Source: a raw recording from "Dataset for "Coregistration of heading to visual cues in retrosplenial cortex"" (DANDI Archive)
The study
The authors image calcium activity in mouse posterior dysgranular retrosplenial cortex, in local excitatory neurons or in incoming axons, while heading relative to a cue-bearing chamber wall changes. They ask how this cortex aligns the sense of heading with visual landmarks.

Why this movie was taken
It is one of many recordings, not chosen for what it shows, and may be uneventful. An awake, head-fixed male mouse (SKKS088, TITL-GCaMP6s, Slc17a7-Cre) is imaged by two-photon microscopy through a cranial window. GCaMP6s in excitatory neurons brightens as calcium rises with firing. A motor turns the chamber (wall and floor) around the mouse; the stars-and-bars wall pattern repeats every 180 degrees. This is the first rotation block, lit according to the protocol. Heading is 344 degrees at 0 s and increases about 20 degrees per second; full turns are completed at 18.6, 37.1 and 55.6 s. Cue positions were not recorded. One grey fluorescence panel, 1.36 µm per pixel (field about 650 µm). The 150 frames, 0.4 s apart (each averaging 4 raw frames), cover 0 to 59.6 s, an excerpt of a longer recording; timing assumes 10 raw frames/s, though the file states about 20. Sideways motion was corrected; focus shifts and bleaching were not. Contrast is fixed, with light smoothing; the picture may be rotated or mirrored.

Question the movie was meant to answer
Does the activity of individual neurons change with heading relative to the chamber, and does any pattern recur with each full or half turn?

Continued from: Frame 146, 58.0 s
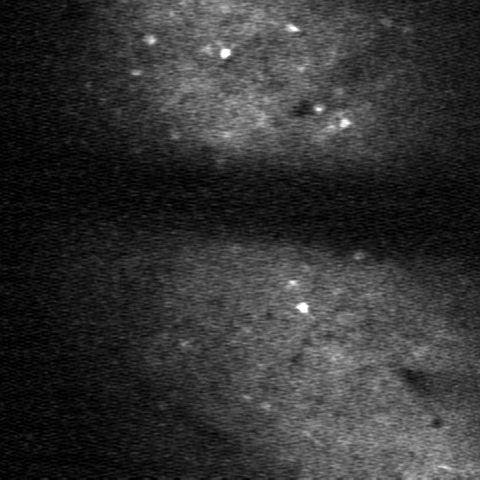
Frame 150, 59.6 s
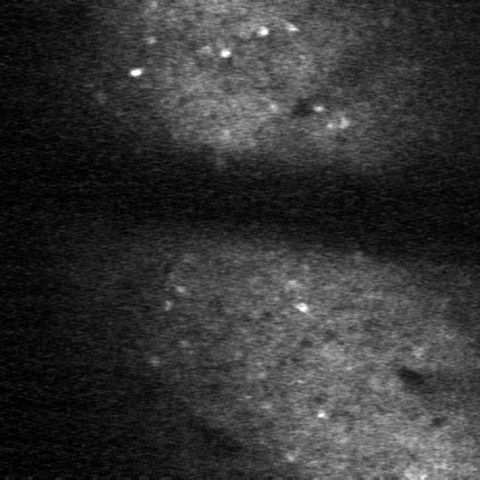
Firing passes to another scattered set of neurons as heading moves from about 31 to 62 degrees. An upper soma at the tissue's side margin, faint until 58.4 s, climbs at 58.8 s and is intense by 59.2 s; another near the upper edge emerges at 59.2 s and is bright by 59.6 s. Across the band, two somata at the side margin appear between 58.8 and 59.2 s, and one lower down strengthens to 59.6 s. The dendrite-bearing cell and its neighbour dim, probably as spiking slows and calcium clears. These opposite, staggered changes favour local bursts, although the lost lower-edge process suggests some depth motion.

The side-margin soma was bright at these headings in the first and third turns but dim in the second, and the cell near the upper edge fired here in the first two turns but not in the third, so neither recurs reliably. The upper cell that was a loose candidate at 0, 20 and 36 s stays silent on this fourth approach. Individual neurons clearly change activity during rotation, but no tight full- or half-turn recurrence is established. Testing tuning needs tracked cells, corrected for focus, over more turns.

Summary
Excitatory neurons in this retrosplenial patch fire in sparse bursts with their own timing, on top of shared episodes when many become active together. GCaMP6s reports each burst as a steep rise and a slower fade, as calcium enters with spikes and is then cleared. In other work, this cortex combines visual landmark and head-direction signals (PMC6055052); with the head fixed, wall cues and floor motion must supply the turning. After scattered bursts, nearly twenty somata and the neuropil brightened together around 9.6 s and faded together by about 13.6 s. A quiet spell followed, with a few cells active, notably one at the dark band's margin. The broadest episode began at 22.8 to 23.6 s, near 66 to 80 degrees, and peaked around 25.6 s, with neuropil up by about a fifth or more. Activity then narrowed to the lower tissue edge by 34.8 s and to upper-tissue cells near 40 s. A new group came on from 42.4 s, another shared rise followed at 49 s, and the 42 s group returned from 55 s. Small depth shifts accompanied several of these changes, especially near 23 and 49 s.

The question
Partly. Individual neurons clearly changed activity during rotation, but no pattern tied to heading recurs. Among the 120 brightest sources, each trace compared with itself one full turn later gives a mean correlation of about -0.09, and half a turn later about 0.05. Only one source peaks consistently across all three turns, no more than the two or so expected by chance; the same comparison does find repeating sources in another mouse's recording. Single cells agree. The margin cell was quiet at 1 to 3 s but intense at the same headings near 20 s, and the cells lit from 42 to 49 s were mostly silent at those headings in earlier turns. One lower neuron fired at 1.2 to 2.0 s and again near 10.0 s, about half a turn on, but not consistently later. Long responses, depth shifts and only about three turns mean weak tuning cannot be excluded.

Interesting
First, two touching somata at the band's margin were both faintly visible at 0 s. One was already bright when the other joined it, at 10.0 s and again at 24.4 s, and each time both faded together. They may share input, though optical overlap could mix their signals. Confidence is low to moderate. Depth stacks, neuropil-corrected traces and sparse labelling would separate them.

Second, the group that came on at about 90 to 140 degrees from 42.4 s returned near 325 to 25 degrees from 55 s, after being largely silent for the first 40 s. Shared input or brain state could group these cells, but the imaging plane also looks most alike at those two times, so depth may explain it. I am confident that they recur away from their first headings, not why. Volume imaging with a calcium-insensitive red marker would tell.

Third, shared episodes began near 170, 66 to 80 and 212 degrees but subsided around 230 to 310 degrees on each turn. Movement or arousal could start them, and the common ending may be chance with three examples. Confidence is low. Pupil and body video over many turns would test this.

